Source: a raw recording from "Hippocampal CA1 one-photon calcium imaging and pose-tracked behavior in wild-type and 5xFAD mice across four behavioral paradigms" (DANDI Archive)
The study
A collection of miniscope recordings from dorsal hippocampal CA1 of freely moving mice in three open-field tasks and a contextual fear task, made for asking how CA1 cells represent place, movement, objects and context across days, genotypes and treatments.

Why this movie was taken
It is one recording of many, not chosen for its content. Wild-type female H06, 7 months old, is in a 44 x 44 cm arena with four fixed objects, day 4 of 4; no drug is listed. Virally expressed GCaMP6s brightens as calcium rises in active neurons. Left: fluorescence, fixed contrast. Right: local dF/F above each pixel's 30th percentile, diffuse background removed, black 0 to white +8.6%; field-wide changes show only on the left. The 59.43 s clip starts 406 s into the session; 178 frames, each averaging 10 (about 0.34 s), so faster changes are blurred. Pixels are 2.22 µm. The video was motion-corrected by the authors; lossy compression leaves blocky texture. The mouse is not shown: scoring puts it by the wall throughout, at 0-1 cm/s (2 s means), motionless at 19.5-20.5, 25.8-28.0 and 29.9-33.8 s.

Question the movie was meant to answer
Which spots in the field change in fluorescence during this minute, when and where, and is there any relation to the scored behaviour?

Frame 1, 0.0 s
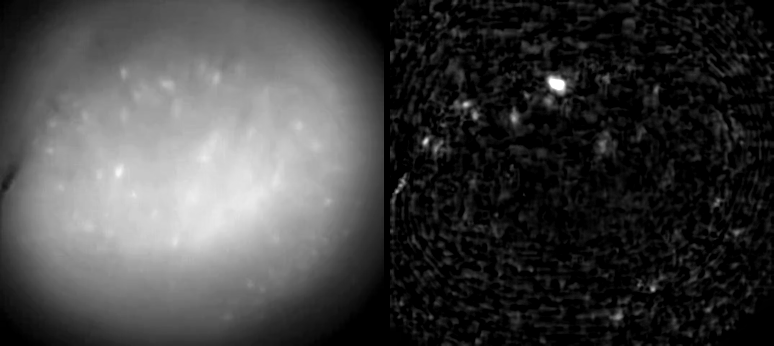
The system is dorsal CA1 of a freely moving mouse, where the virus has given neurons, probably mostly pyramidal cells, GCaMP6s. When such a cell fires, especially in a burst, calcium enters through voltage-gated channels, binds the sensor and raises its fluorescence. Pumps and buffers then clear the calcium, and the slow sensor stretches milliseconds of spiking into a signal lasting a second or more. In other work, sparse subsets of CA1 cells fire at particular places during running, and brief population bursts accompany sharp-wave ripples at rest. This mouse stays by the wall at 0–1 cm/s, so the minute mainly probes which cells are active during near-immobility and can say little about place coding.

At the start, activity is sparse. One cell is strongly active, saturating the dF/F scale at a compact spot some tens of microns across, wider than a soma probably because one-photon light scatters. A few weaker spots on the same side of the field may be other cells partway through a rise or decay; one frame cannot tell. The raw fluorescence shows many more bright points over a diffuse glow, mostly without matching dF/F, so these probably reflect resting sensor brightness, with out-of-focus cells and neuropil supplying the haze.

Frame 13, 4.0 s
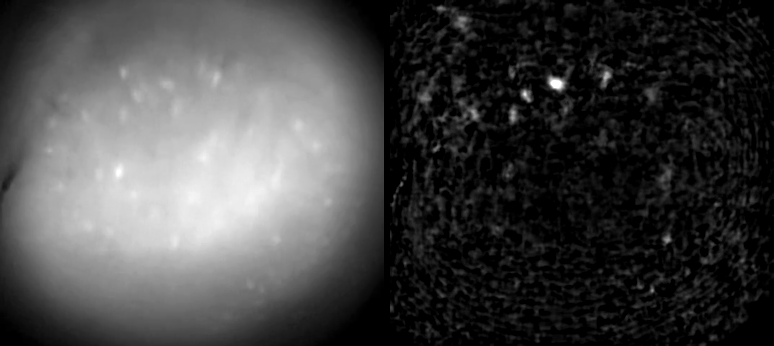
The strongly active cell holds its calcium signal high throughout these 4 s, while neighbours around it switch on and decline at different times. Its spot still saturates the dF/F scale but shrinks somewhat, which fits either slow decay of a very large transient, hidden by clipping, or continued firing that keeps refilling calcium.

The weaker spots can now be sorted. One nearby cell was still rising at 0 s, peaks around 0.7–1.3 s, then fades over the next few seconds, as expected for slow GCaMP6s after a short burst. A second, between it and the dominant cell, was silent at first, is brightest near 2 s and is still lit. A third, on the dominant cell's other side, emerges by about 1.3 s and persists weakly. The pair near the field's edge loses its signal by about 2 s.

These staggered onsets argue against one shared population burst driving them all. With the mouse scored as slow throughout, no behavioural link can be tested yet.

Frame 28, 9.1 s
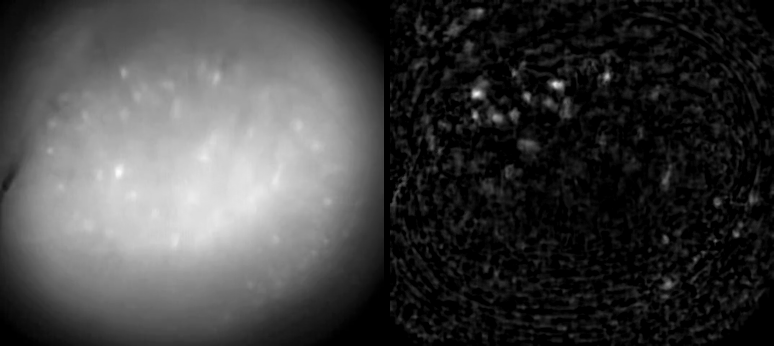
CA1 now recruits neurons in small groups, the first of them spread across the whole field. Between 4.0 and 4.7 s two cells, one at the field's edge and one between it and the dominant cell, light up strongly, with a weaker third nearby that has mostly faded by 6 s. A small cell at the opposite edge, silent at 4.0 s, climbs with them to a peak near 5.0 s. The inner cell has lost more than half its signal by 7.4 s while the edge cell lingers past 8 s, so their calcium loads or later firing differ. By 9.1 s a second group has appeared: a bright cell and several weaker neighbours, all dim at 8.1 s. A diffuse patch, probably out-of-focus cells or neuropil, brightens with both groups.

Shared input, perhaps a ripple-associated burst, could produce such clustering, but sampling is too coarse to prove synchrony and there is no field recording. The raw glow is also about 9% brighter by 4.7 s than at 3.4 s, so the first group rides on a field-wide change that may include neuropil.

The dominant cell stays clipped to about 5 s and then declines, with a small rebound near 8.4 s; so slow and uneven a loss suggests firing continued for part of this time. The mouse is still scored as slow, so neither group has a clear behavioural match.

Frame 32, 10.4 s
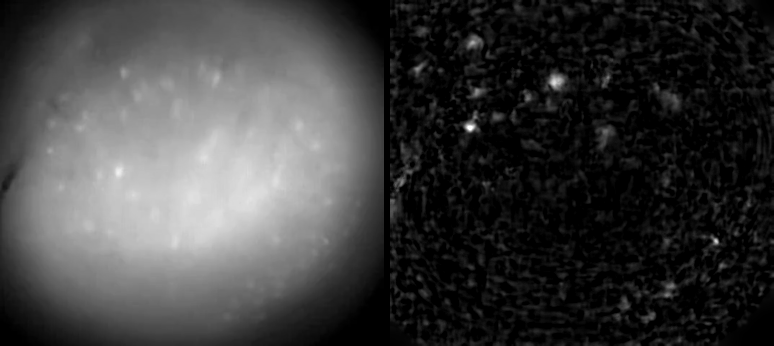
CA1 adds another strongly active neuron to the group seen at 9.1 s, while the cells that lit first are already losing calcium. The new cell is almost dark at 9.1 s, saturates the dF/F scale by 9.4 s and is still bright at 10.4 s, though its spot has shrunk. A rise within one or two samples and a hold of about a second fit a burst followed by slow GCaMP6s decay. Its neighbour, the group's brightest cell at 9.1 s, dims from 9.4 s onward, and the weaker members and diffuse patch fade too. The group was therefore recruited in at least two steps, which weakens the idea of a single shared burst, though not of a short sequence. A few weak spots also brighten at the opposite edge from 9.4 s.

At 10.4 s the site of the dominant cell, which had been fading, broadens again, and its centre moves about 6 µm in one sample. A new spot and two diffuse patches appear together with it. Resting cells across the field keep their positions to well under 1 µm, so sideways tissue movement does not explain this; an overlapping neighbour that has started to fire is more likely at the old site, and a small focus change is not excluded for the patches. The mouse remains slow, so no behavioural match emerges.

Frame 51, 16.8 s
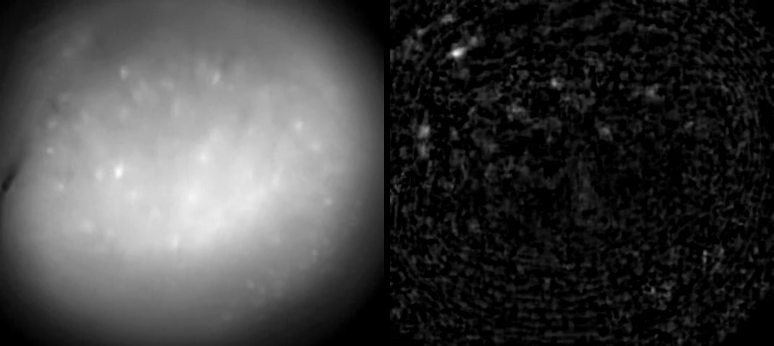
CA1 keeps passing activity among small sets of cells, and no set stays active throughout. The renewed source at the dominant cell's site holds its calcium up to about 13 s, then declines; a plateau this long suggests repeated firing refilling GCaMP6s. Its more central neighbour, only a diffuse patch at 10.4 s, becomes a compact spot by 10.7 s, is strongest again near 12.4 s and fades by 15.8 s, also like a sustained or repeated transient. The other patch of 10.4 s soon weakens and remains unexplained.

The late member of the earlier group decays by about 12.4 s. Several small spots at the opposite edge, some already faintly lit, are brightest together near 11 s and have weakened by 13.4 s. A broad, blurred source beside the brightest resting cell appears at 11.4 s and is nearly gone by 12.8 s, probably deep cells or neuropil. After a quieter moment around 14.8 s, a side-by-side pair near the edge lights at 15.1 s and another cell brightens strongly at 16.1–16.8 s.

The raw glow also rises toward 16.8 s, perhaps from neuropil, blood-flow or focus changes. The mouse's 2 s mean speed goes from 0 to 1 cm/s for 16–18 s, so the glow may follow slight movement, but the pair lit before that.

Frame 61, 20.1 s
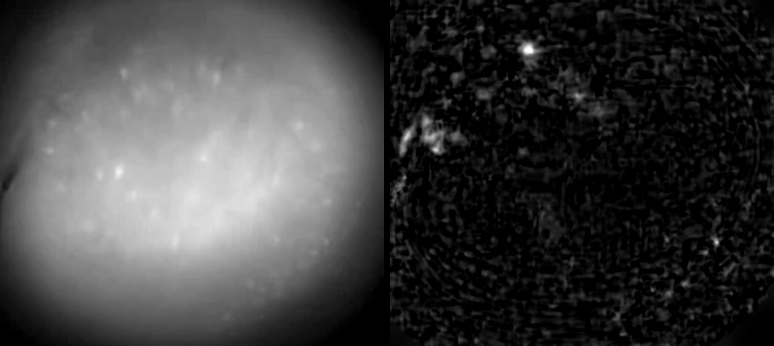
CA1 hands activity on again. The cell that was bright at 16.8 s loses calcium while its immediate neighbour lights at 17.5 s, and others near the same edge follow by 18.5 s. A further cell closer to the field's centre peaks near 17.8–18.1 s and is gone by 20.1 s. At 20.1 s a compact cell saturates the scale from nothing visible at 19.5 s, as expected for a burst. It lies where the inner cell of the 4.7 s group was, so the same neuron has probably fired again.

The strongest patch needs more caution. Two weak spots near the edge give way by 18.5 s to a crescent and a curved cluster, bright at 18.8–19.5 s and dimmer by 20.1 s. Resting landmarks around them stay in place to within about 0.5 µm, so sideways movement is a poor explanation, and several overlapping cells stretched by edge optics fit better. A thin line beside the nearby dark notch, which flickers independently, could still reflect a vessel or focus change.

The mouse is scored motionless from 19.5 s. The patch rose before that, and the single reactivated cell after it could be coincidence, so no link to stillness is shown.

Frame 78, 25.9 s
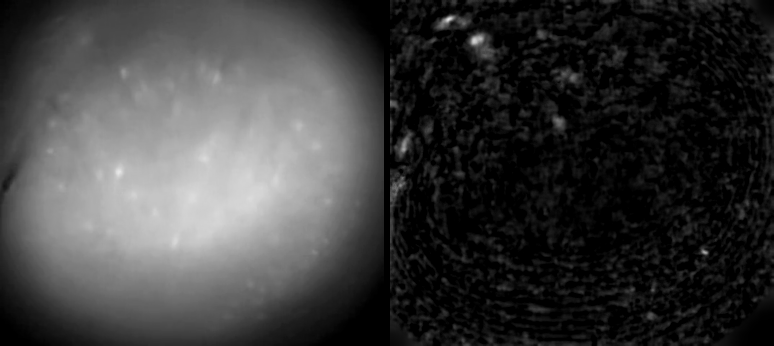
CA1 drops to a brief lull and then recruits a different, scattered set of neurons. The cell that saturated the scale at 20.1 s dims by 21.2 s and is nearly gone by 22.8 s, a GCaMP6s decay fitting a short burst. As it fades, a cell farther inside the field lights alone at 21.5 s, peaks at 21.8 s and decays to a faint trace by 23.5 s. The edge crescent and its cluster fade over the same seconds, leaving the field almost quiet near 22.5–23.5 s.

A tiny spot at the opposite edge, faint at 22.8 s, is strong at 23.8–24.8 s and then weakens. A more central cell lights by 24.8 s, beside a broader, more blurred neighbour visible since 23.8 s. An elongated edge spot jumps to near saturation at 24.2 s and dims from 25.2 s, and a bright cell appears next to it by 25.9 s.

The crescent returns by 24.2–24.8 s without its cluster, so the two change independently, as separate cells would. The crescent could be a cell stretched by edge optics.

Most of these rises precede the motionless bout scored from 25.8 s, so stillness did not trigger them.

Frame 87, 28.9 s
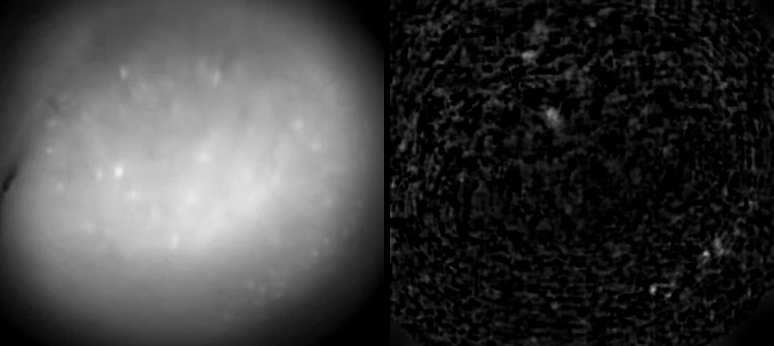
CA1 hands activity from the edge cells to a different small group nearer the centre. The bright edge cell and its elongated neighbour lose calcium gradually after 25.9 s and are faint by 27.9 s, while the crescent is lost by 26.9 s. Another cell near that edge is bright at 26.9 s and already much dimmer by 27.5 s.

As the more central cell fades, a slightly offset spot lights strongly by 27.5 s, peaks near 27.9 s and dims by 28.9 s. The offset suggests an overlapping neighbour rather than the same cell firing again. Another cell closer to the edge rises with it and decays more slowly, so shared input is possible but unproven.

At the opposite edge, the tiny spot fades and then reappears by 28.9 s, probably renewed firing. Thin streaks nearby at 28.2 s look more like local movement than somata.

The central pair peaks within the motionless bout (25.8–28.0 s), but similar transients occurred outside such bouts, so this coincidence is weak evidence for a link.

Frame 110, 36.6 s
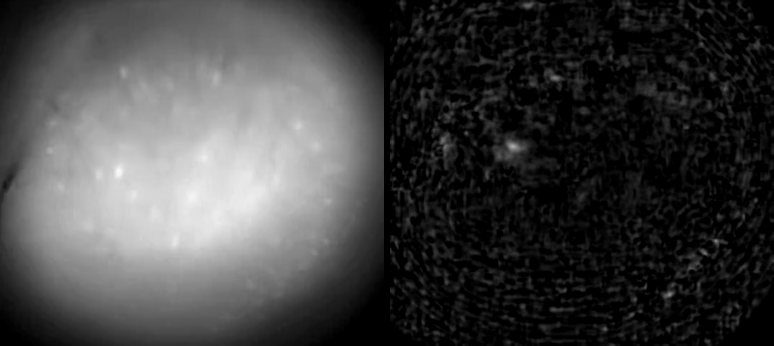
With the mouse motionless, CA1 runs through a spreading sequence of cells. After a near-silent moment at 29.9 s, a cell at the field's edge starts at 30.2 s and saturates alone at 30.6 s. Four or so cells on the same side follow at 30.9 s, two more at 31.6 s, and a strong pair and one inner cell start at 31.9 s and peak near 32.2–32.6 s. Onsets therefore spread over about 1.7 s, far longer than one sharp-wave ripple, so a single population burst cannot account for all of them; several bursts or a slow hand-over are possible, and there is no field recording. The brightest resting cell shows no matching change, so a whole-field shift explains it poorly. Many cells were lit at once, but no more than around 4.7 s.

The weaker members fade by 32.9 s, while the pair and first cell decay more slowly. An elongated cell, about 13 µm from the cell that dominated at the start, lights at 32.9–33.2 s with another at the edge, and dims to a trace by 36.6 s. By then a new cell with a diffuse halo is active, and the raw glow has risen.

The sequence falls within the motionless bout (29.9–33.8 s), so stillness permits such recruitment. The two earlier bouts had no comparable sequence, so the link is only suggestive.

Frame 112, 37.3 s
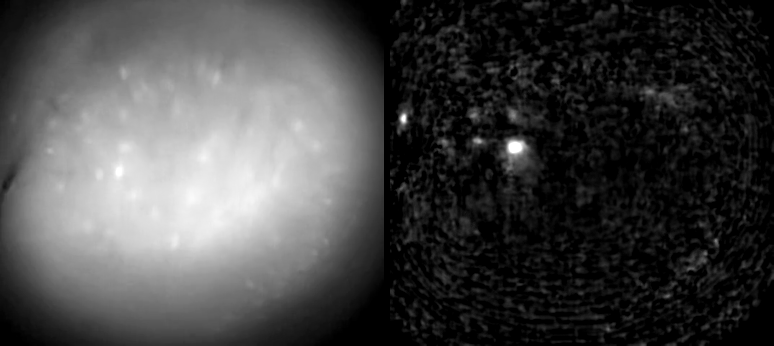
The cell that had just become active at 36.6 s drives its calcium much higher, and several neighbours begin to join it. Its signal climbs in each sample and saturates the dF/F scale over a broader spot by 37.3 s. A climb over about 0.7 s fits the slow rise of GCaMP6s to a burst, or further spikes adding calcium. The halo persists on one side, so it may include neuropil or an out-of-focus cell as well as scattered light.

A cell at the nearby edge follows, faint at 36.6 s and bright by 37.3 s, when three weaker spots also emerge between and beside these two. The strong cell therefore led by at least one sample. Shared input could still link them, since sensor rise differs with spike number. Sideways tissue movement is unlikely, because resting cells keep their positions to within about 0.5 µm. The whole field also glows about 5% brighter than at 36.6 s, and the brightest resting cell gains a weak signal of about 2% with it, so neuropil or another field-wide change accompanies the recruitment.

The mouse is outside any scored motionless bout, and its 2 s mean speed goes from 0 to 1 cm/s at 36 s. The group starts as the animal begins to stir slightly, a coincidence worth following.

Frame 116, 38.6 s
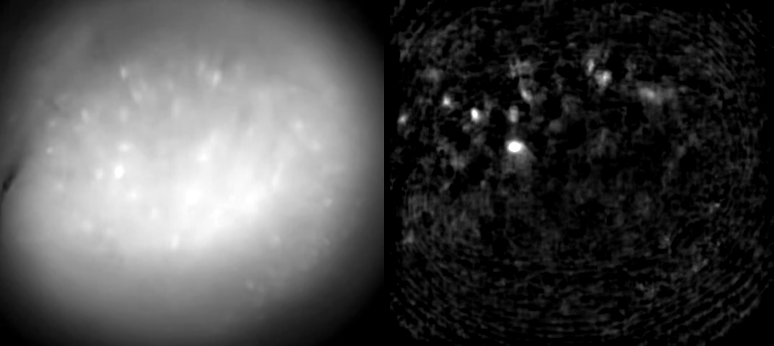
CA1 keeps its strong cell active while the surrounding group changes membership. That cell stays saturated, shrinking only slightly, so either it is still firing or clipping hides a slow GCaMP6s decay. The edge cell that joined at 37.3 s has lost nearly half of its signal. The three weak neighbours diverge: one climbs steadily and is bright by 38.6 s, one holds weakly, and one fades. A further cell toward the edge emerges by 37.9 s and strengthens. Such different courses suggest separate firing histories, even if shared input started the group.

Farther off, a pair of spots grows from 37.9 s, and a diffuse patch narrows into a streak by 38.6 s. The pair overlies points already bright at rest while the raw glow rises, yet its contrast against nearby tissue gains well over half since 36.3 s as the glow gains about 11%, and other resting spots gain nothing like as much. Glow or focus alone therefore explains the pair poorly, and firing fits better. The brightest resting cell cannot serve as a reference here, because it is at the top of the display range.

The mouse remains at about 1 cm/s, outside a scored motionless bout, so both the recruitment and the glow coincide with slight movement, though coincidence alone does not tie them.

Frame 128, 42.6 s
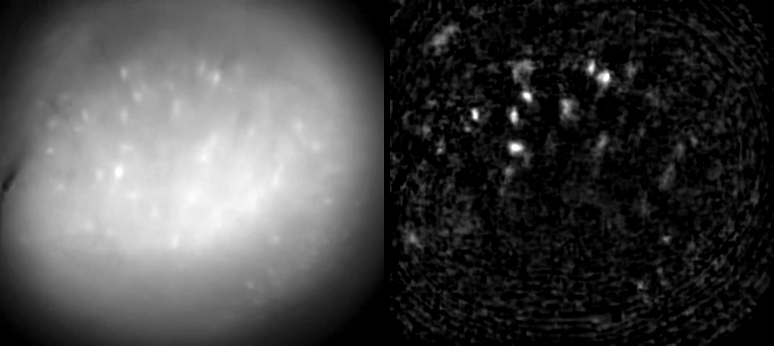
CA1 reaches its broadest activity so far: 15–21 separate sites are lit at once, against at most about a dozen earlier. A core stays active for seconds and several members gain calcium again. The strong cell, high since about 37 s, keeps a near-saturated centre but shrinks by 42.6 s, so slow GCaMP6s decay or dwindling firing fits. Its bright neighbour persists and then weakens. The weakly holding neighbour climbs to a peak near 42.0 s, while a faint streak above it becomes a compact, bright cell by 41.3 s. The distant pair, one member dipping near 40 s, peaks near 42.0 s, suggesting renewed firing. A broader, blurred source, probably a deeper cell, joins by 41.3 s. The site that lit at 20.1 s is active again at 40.0–42.3 s, and near the edge one cell fades by 40.0 s as another works from about 39.3 to 41.0 s.

The raw glow crests twice, at 39.3 and 41.3 s, about 20% above its level at 35 s, and is falling by 42.6 s while the pair stays bright. The glow probably adds neuropil or other field-wide signal, but the unequal courses favour separate firing.

This crest falls in the clip's longest run of about 1 cm/s (36–42 s). Slight movement and wide recruitment coincide, without showing which leads.

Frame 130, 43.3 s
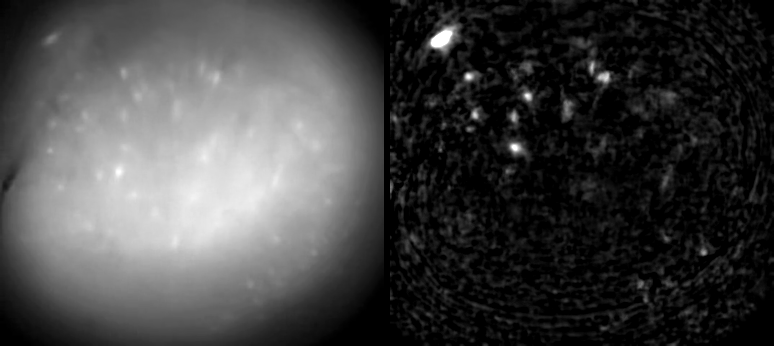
One CA1 neuron at the field's far edge now produces one of the clearest calcium rises of the clip, while the long-active core winds down. Only a diffuse patch at 42.6 s, it saturates the dF/F scale by 43.0 s and spreads a little by 43.3 s. The raw image also gains a distinct elongated spot there, so this is not merely dF/F amplified by a dim baseline. A strong burst loading GCaMP6s with calcium fits best; the elongation may come from edge optics, a proximal dendrite or an overlapping cell.

A second cell, between this one and the core, emerges weakly at 42.6 s and is compact and bright by 43.0–43.3 s. Meanwhile the core's strong cell shrinks further, and its neighbours, the distant pair and the blurred source dim at unequal rates. These opposite changes favour separate firing and decay over a common focus shift.

The mouse is not scored motionless, but its 2 s mean speed has dropped from 1 to 0 cm/s at 42 s, and the raw glow falls by about 5% over these samples. The core's waning thus follows the end of slight movement, whereas the far-edge cell fires against that trend.

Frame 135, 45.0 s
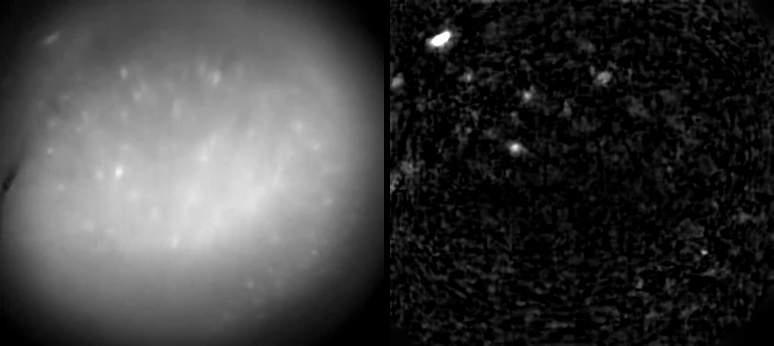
CA1 settles toward quiet, with one neuron at the far edge still carrying a large calcium load. That cell stays saturated for about 2 s and barely shrinks, so either continued firing is topping up GCaMP6s or clipping hides the first part of a slow decay. In the core, the strong cell remains the clearest source but dims gradually, and its neighbours fade to faint traces, as expected once spiking stops and calcium is cleared.

The second cell, sharp at 43.3 s, loses about a quarter of its signal by 43.6 s and half by 45.0 s, an ordinary GCaMP6s decay. The core cells fall at different rates, one of the distant pair hardly changing at 43.6 s, so separate decays explain the waning better than a focus shift.

A diffuse source appears at the border by 44.0 s, peaks near 44.3 s and persists more weakly; a deep cell or an edge effect could explain it. The raw glow falls a further 4–5%, with the mouse's 2 s mean speed at 0 cm/s though no motionless bout is scored. Quieting after slight movement is consistent with a link to activity level, but this is one such decline.

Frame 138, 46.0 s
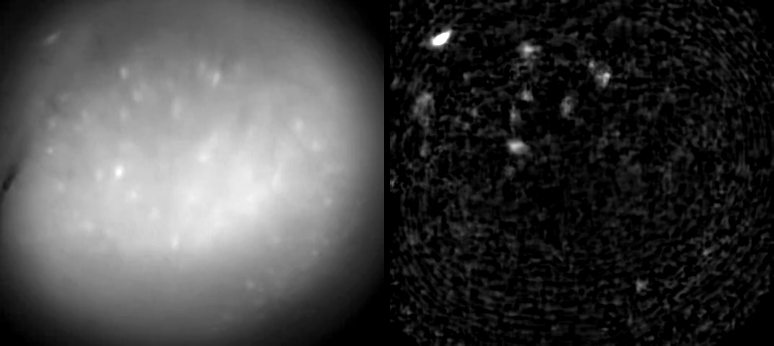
CA1's move toward quiet stalls, although only part of the change looks like new firing. The best candidate lies between the core and the nearby edge: a faint blur at 45.3 s, it grows by 45.7 s and has a compact bright centre by 46.0 s, a climb that fits the slow rise of GCaMP6s during a burst. The same site was lit near 4.7, 20.1 and 40.3 s, so one neuron has probably been recruited again. The far-edge cell stays saturated with only slight shrinkage, so the balance between continued firing and decay hidden by clipping is still unresolved.

The other changes need caution. At 45.7 s the core's strong cell broadens to one side, a neighbour and a thin streak strengthen, and a tiny spot across the field weakens. The raw glow rises about 6% and a ring-like texture spreads in the same samples; sideways shift is well under 1 µm, but a small focus change could contribute. The border source fades, while a broad patch beside it appears by 46.0 s and could be deep cells or neuropil. The mouse's 2 s mean speed stays at 0 cm/s, so this rise in glow shows that the field can brighten without scored movement.

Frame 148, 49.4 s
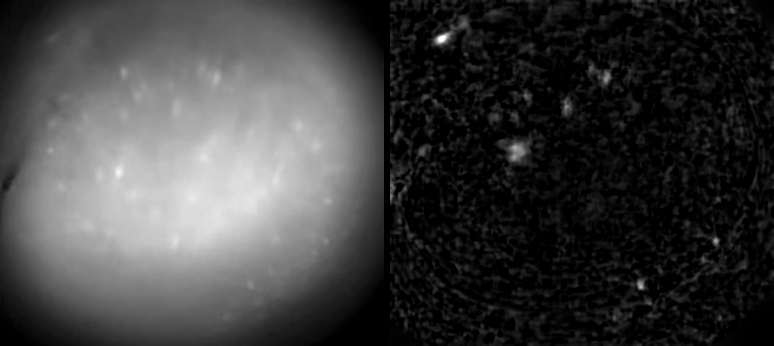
CA1's activity now concentrates around the core's strong cell, while the far-edge neuron slowly loses calcium. The core cell has been lit without a break since 36.6 s; its compact spot of 46.0 s broadens to one side by 46.7 s, is strongest around 47.0–47.7 s and dims unevenly by 49.4 s. Its centre shifts as it grows, so a second, overlapping or deeper neuron has probably joined the first. Sideways movement is a weaker explanation, because resting cells hold their positions to well under 1 µm.

The far-edge cell shrinks steadily and its raw spot fades too, but it is still close to saturation at 49.4 s, more than 6 s after it lit. That is long for GCaMP6s after a single burst, so firing probably continued for part of that time. Another cell near the edge peaks at 47.0–47.3 s and has lost most of its signal by 49.4 s. The distant pair and a neighbour dim and recover, which could be renewed firing or slight focus change. A small spot at the opposite edge, faintly lit since about 40 s, strengthens by 49.4 s. The mouse remains slow, outside scored motionless bouts, and its speed shows no change to match this turnover.

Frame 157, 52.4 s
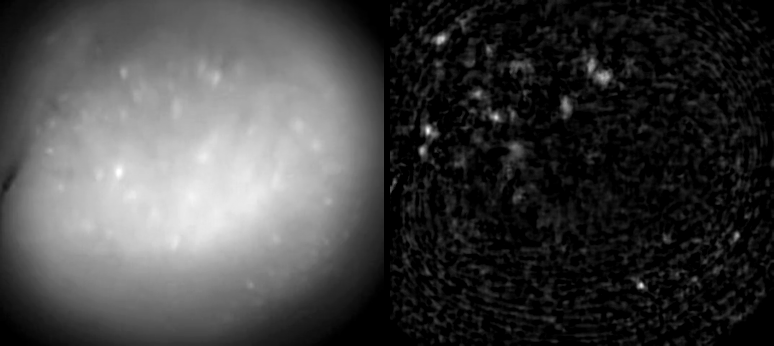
CA1 recruits a pair of neurons at the edge beside the dark notch, as the patch around the core's strong cell slowly loses calcium. The pair is barely traceable at 49.7 s, present at 50.0 s and strong by 50.4 s, and then shrinks together through 52.4 s, as expected if both cells burst close together and GCaMP6s then decayed. One of the two was active alone near 47 s, so it has been recruited again with a different partner. Shared input is plausible. A thin line along the notch is bright at the same time, but it flickers at other times too, and nearby resting landmarks stay within about 0.6 µm, so movement is unlikely to create the pair.

Two compact cells farther in light together at 51.7 s and are dimmer at 52.4 s, after a brief diffuse source nearby. Their sites were lit separately before, near 9 and 22 s. The distant pair, weak around 50.4–51.0 s, strengthens by 52.4 s. Raw glow and ring-like texture also rise then, so a field-wide or focus change could enhance that recovery.

The elongated far-edge cell still glows at 52.4 s. The mouse remains slow, outside motionless bouts, giving no behavioural match.

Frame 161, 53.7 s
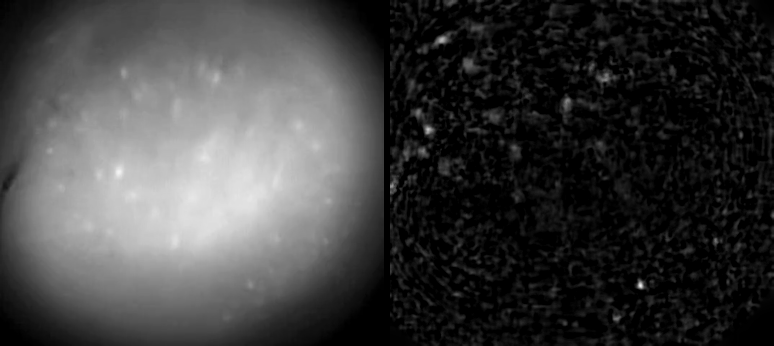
CA1 is mostly losing calcium signal over this second, with little strong new recruitment. The edge pair keeps decaying, unequally: one cell stays compact while its partner is faint by 53.7 s. Of the two cells farther in, one is lost by 53.4 s and the other is only a weak blur at the end. The distant pair also weakens as the raw glow falls and the ring-like texture breaks up, which strengthens the suspicion that a field-wide or focus change helped produce its earlier recovery.

A uniform optical dimming cannot explain everything. The small cell at the opposite edge stays bright, and has been lit for more than 10 s while slowly strengthening, so repeated firing probably keeps refilling its GCaMP6s. Beside the edge pair, a diffuse source grows to 53.1 s, looks two-lobed at 53.4 s and then fades; another broad source strengthens nearer the elongated edge cell. Both could be deep neurons or neuropil. The mouse stays slow, outside scored motionless bouts, so the decline has no behavioural match.

